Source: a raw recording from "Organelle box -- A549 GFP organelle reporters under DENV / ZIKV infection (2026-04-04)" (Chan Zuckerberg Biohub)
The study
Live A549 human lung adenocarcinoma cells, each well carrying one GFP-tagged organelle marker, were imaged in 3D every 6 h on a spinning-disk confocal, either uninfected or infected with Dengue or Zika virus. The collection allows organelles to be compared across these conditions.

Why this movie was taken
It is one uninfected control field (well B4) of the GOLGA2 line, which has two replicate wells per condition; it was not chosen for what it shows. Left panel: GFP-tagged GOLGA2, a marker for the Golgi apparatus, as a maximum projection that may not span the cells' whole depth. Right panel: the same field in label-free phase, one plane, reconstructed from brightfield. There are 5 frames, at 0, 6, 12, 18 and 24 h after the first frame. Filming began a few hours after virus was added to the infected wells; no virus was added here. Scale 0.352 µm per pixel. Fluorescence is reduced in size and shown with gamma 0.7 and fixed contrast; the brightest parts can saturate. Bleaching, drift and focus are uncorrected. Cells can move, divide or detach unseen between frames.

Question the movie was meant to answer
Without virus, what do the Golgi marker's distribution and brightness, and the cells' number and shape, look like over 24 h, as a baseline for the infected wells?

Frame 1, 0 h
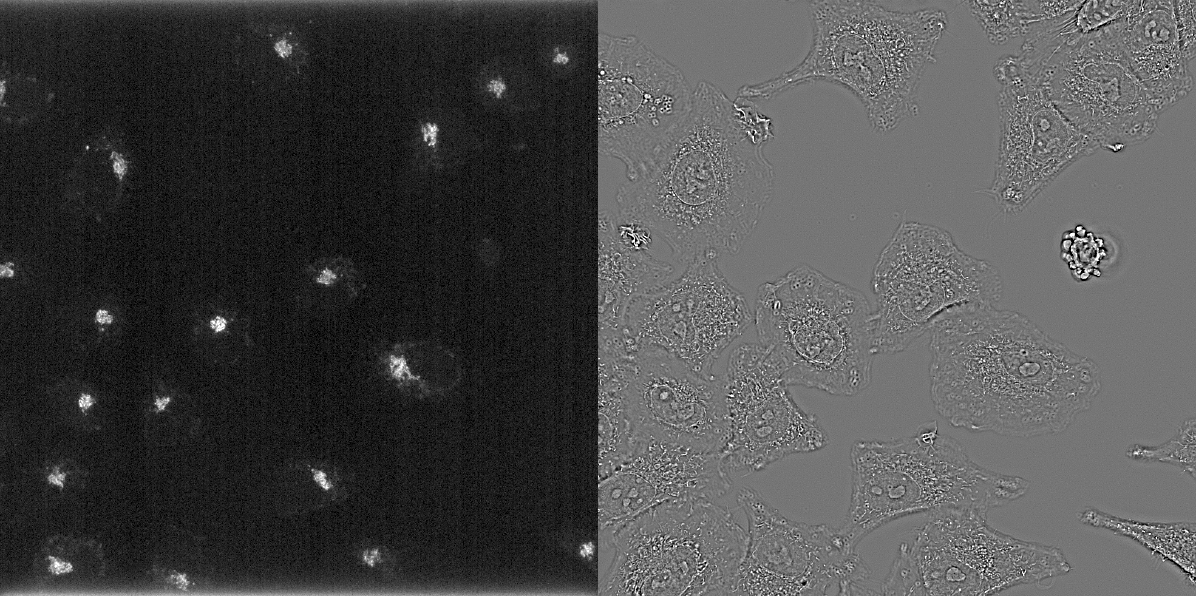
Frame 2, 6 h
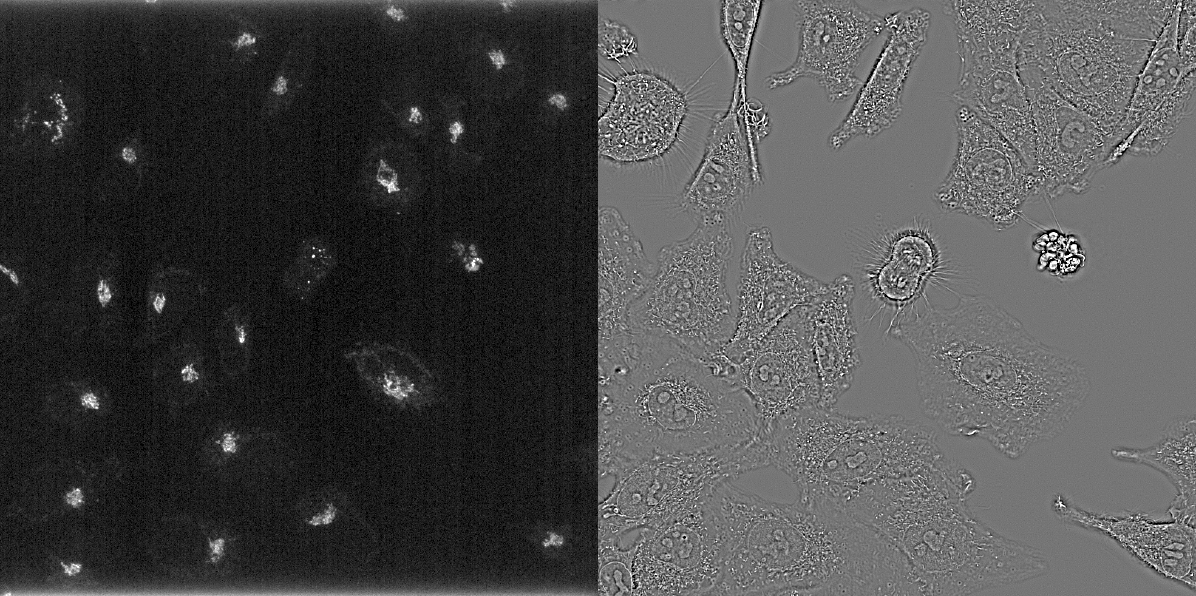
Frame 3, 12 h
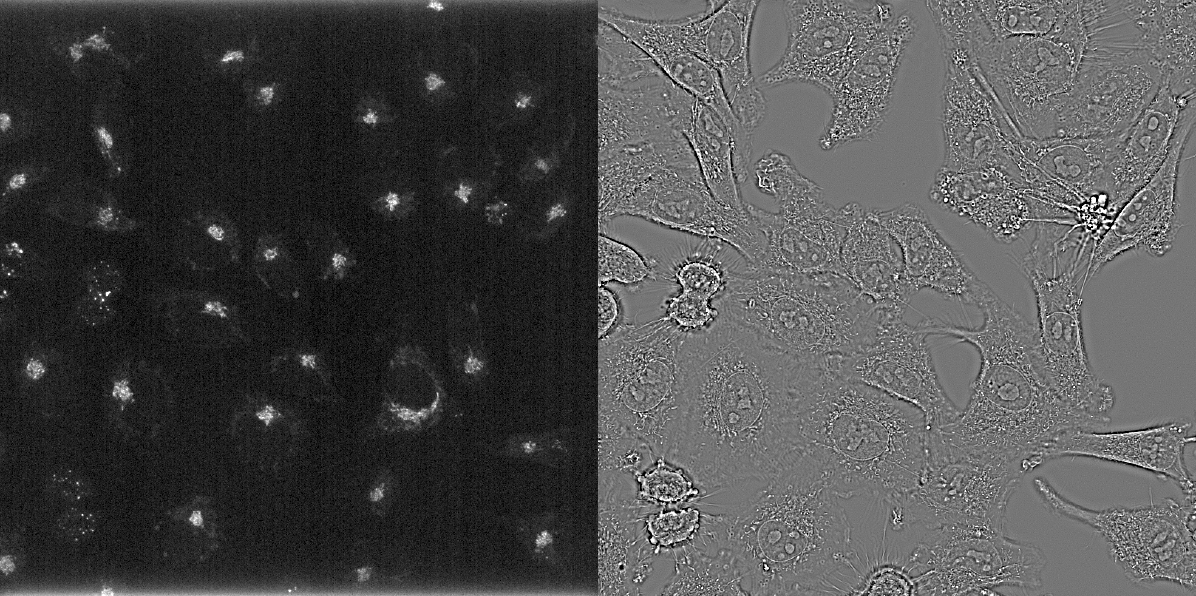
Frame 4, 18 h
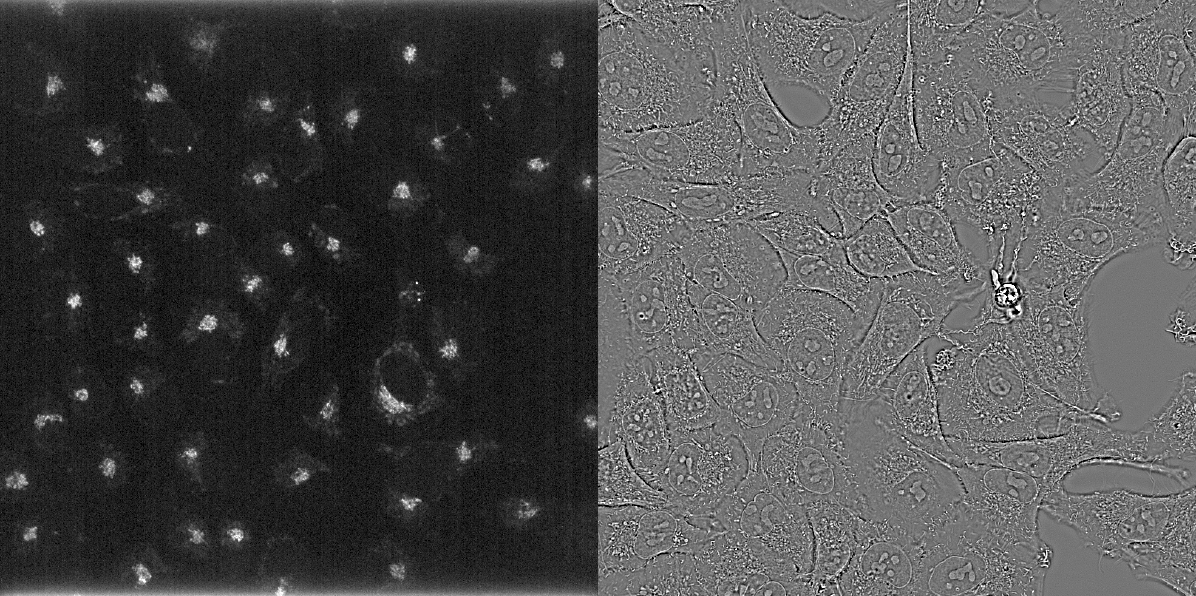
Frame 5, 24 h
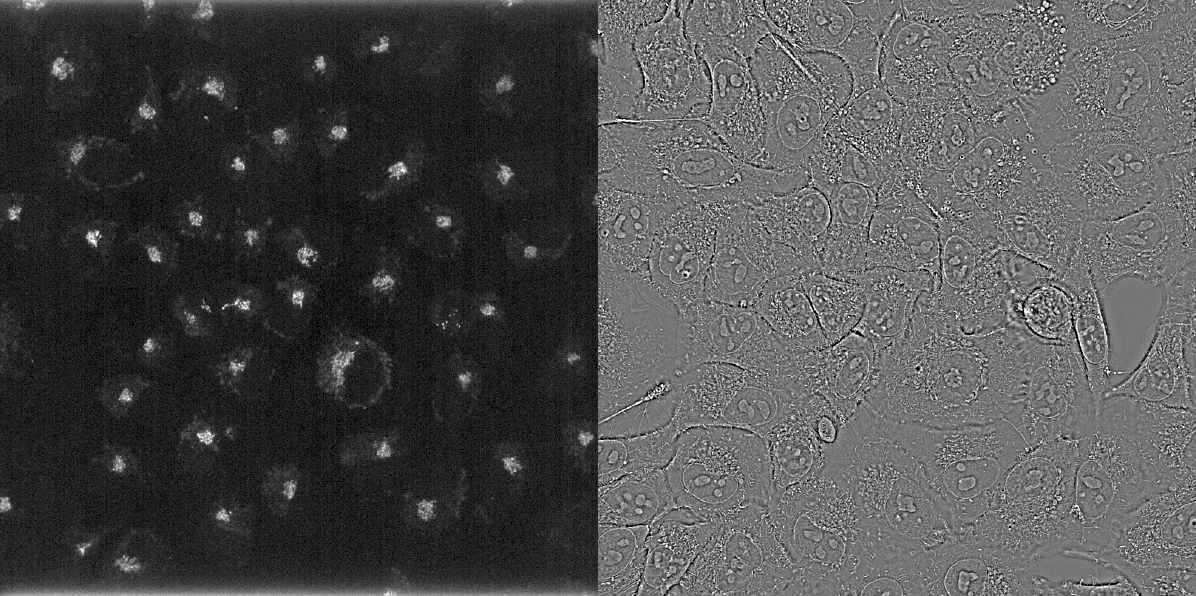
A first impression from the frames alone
A cell that probably never divides keeps an extended Golgi that partly encircles its nucleus and changes side. Seen: most cells hold one compact GOLGA2 cluster, but this cell has a larger perinuclear Golgi from 0 h. It becomes a broad crescent with a faint, nearly closed rim around a dark nucleus at 12 to 24 h. The main mass lies on different sides of the nucleus at different times, and at 18 to 24 h it moves along the nuclear edge without scattering. Earlier notes record about twice the typical signal at 0 h and a nucleus of roughly 300 square micrometres at 24 h, against about 200 to 225 in three other cells. Known: the Golgi normally gathers at the centrosome, and nuclei can rotate relative to it. Inference: the cell may be endoreduplicating, have extra or separated centrosomes, or have enlarged through a G2 arrest, so its Golgi is no longer focused at one point. Rotation of the nucleus and Golgi together is possible, as is a centrosome walking around the nucleus. Identity across 6 h gaps is probable, not proven.

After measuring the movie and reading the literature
One cell keeps a large, nucleus-hugging Golgi
In an uninfected culture, one spread-out lung cancer cell, with no division seen in 24 hours, had a Golgi two to three times brighter in total than its typical neighbour's, lying partly around its nucleus much as Golgi are known to do late in the cell cycle; why it did so was not tested.

No marker for DNA, cell-cycle stage or centrosomes was filmed, and only a maximum projection is available, so the cause of what follows is untested.

What is seen is real. In this uninfected field most A549 cells hold one compact Golgi cluster, but the spread cell right of centre has the largest cluster in 5 of 5 frames: 70-87 µm² against medians of 26-35, and 1.9 to 3.0 times the median signal. The rising ratio comes mainly from neighbours' clusters shrinking. The Golgi also covers more of the nuclear circumference than in any of 29 neighbours at 24 h and 9 at 0 h, under all six measurement settings tried. Among 437 cluster-frames in three other control fields, one reaches its size, and that one is no crescent.

Several parts of the account do not hold. The ring does not clearly begin at 12 h: it was partly present earlier, and its early completeness depends on how background is set, though it is fuller at 24 h than at 0 h in all settings. The nucleus was not unusual at 0 h (about 210 µm² in phase, 278 inside the GFP rim, neighbours 177-319). Phase suggests growth to about 330 by 24 h, but the GFP rim gives no net change. And the Golgi does not steadily walk round the nucleus: its bearing shifts about 100 degrees and then returns, and over the first 6 h the nucleus moved about twice as far as the Golgi. Drift could not be measured.

The most likely reading is an interphase cell, not seen to divide, whose Golgi lies along its nuclear envelope. That layout is published for RPE1 cells in S phase and G2, and needs no centrosome (PMC7290758), so extra or separated centrosomes are not required. Stage alone is not enough: the Golgi was already double at 0 h, and 0 of 29 neighbours look similar although many should be in S or G2. Extra DNA, a senescent-like state or high reporter expression remain open. Projection could have made the faint rim and, less likely, part of the crescent, which overlies the nuclear outline at 6 h and partly at 24 h. Faint rims around compact cores also occur in other controls.

What is left as new is one strong, lasting example in an untreated A549 cell. The archive's 3D stacks, measured across all 18 control fields for nuclear and Golgi volume, would decide whether it is more than that.

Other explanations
1. Polyploid or endoreduplicating cell, with or without extra centrosomes (about 0.22). For: the largest Golgi in 5 of 5 frames; the largest phase nucleus at 24 h; if the nucleus hardly grew (GFP rim), it was large-ish throughout. Against: at 0 h it lies inside the neighbours' range; a single nucleus; 24 h area hardly above the largest 0 h neighbour (319). Not testable without DNA.
2. Senescent-like or very spread cell, or high reporter expression (about 0.14). For: a wide lamella at 0 h; dispersed GM130 in senescent fibroblasts. Against: the other flat giant cell has a dim punctate Golgi (n=1); expression does not itself make a crescent.
3. Projection: a compact Golgi draped over a tall nucleus, plus weak cytoplasmic GFP excluded from the nucleus making the faint rim (about 0.1 for the crescent; the faint rim could well be this). For: at 6 h, and partly at 24 h, the bright mass overlies the nuclear outline. Against: at 12 and 18 h it follows the nuclear edge; 0 of 29 neighbours under the same projection match.
4. Different cells at this position (about 0.04). Against: rank 1 in all frames, same dominant nucleolus.
Motion alone: from 12 to 18 h nucleus and Golgi turn the same way (about 23 and 40 degrees); from 0 to 6 h the nuclear axis does not follow the Golgi. Rotation and a walking centrosome cannot be separated at 6 h sampling.

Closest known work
NEAREST, PMC7290758 (opened in passages): RPE1 cells, 3D live imaging; Golgi compact in G1, extending along the nuclear envelope in S, largely encircling the nucleus in G2; occurs without centrosomes and needs microtubules. Same: the layout. Left as new: only that one untreated A549 cell shows it strongly, with an oversized Golgi present at 0 h and no division seen in 24 h.
PMC6199859 (opened in passages): staurosporine makes flat, non-dividing polyploid A549 giants; no Golgi data in the passages read; our cell is untreated.
PMC10425843 (opened in passages): induced centrosome amplification displaces and disperses the Golgi (GM130); here the Golgi is an expanded crescent and centrosomes are unseen.
PMC4661525 (opened in passages): GM130 compact in young, dispersed in senescent fibroblasts; here not scattered.
PMC6471639 (not opened, abstract): GOLGA2 mRNA is induced in G1, so brightness may vary with the cycle.
PMC10294536 (not opened, abstract): a crescent-like Golgi ribbon is the usual mammalian appearance.

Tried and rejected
Drift by template matching: r<0.3, discarded. Rim coverage against nuclear area in 29 neighbours: Spearman -0.02, p=0.93, which speaks against a simple 'bigger nucleus, fuller ring' rule; bright Golgi area against nuclear area 0.41, p=0.03. Nuclear growth: supported by phase, not by GFP rim; the GFP measure is itself pulled by the bright Golgi mass. My earlier statement that the ring builds up from 12 h was withdrawn after the sensitivity test (a check was the same script, which crashed). Rim coverage fails for a Golgi lying over the nucleus and for dim cells. Nucleolus tracking could not separate rotation. Rim coverage was not run on all nuclei of the other control movies.

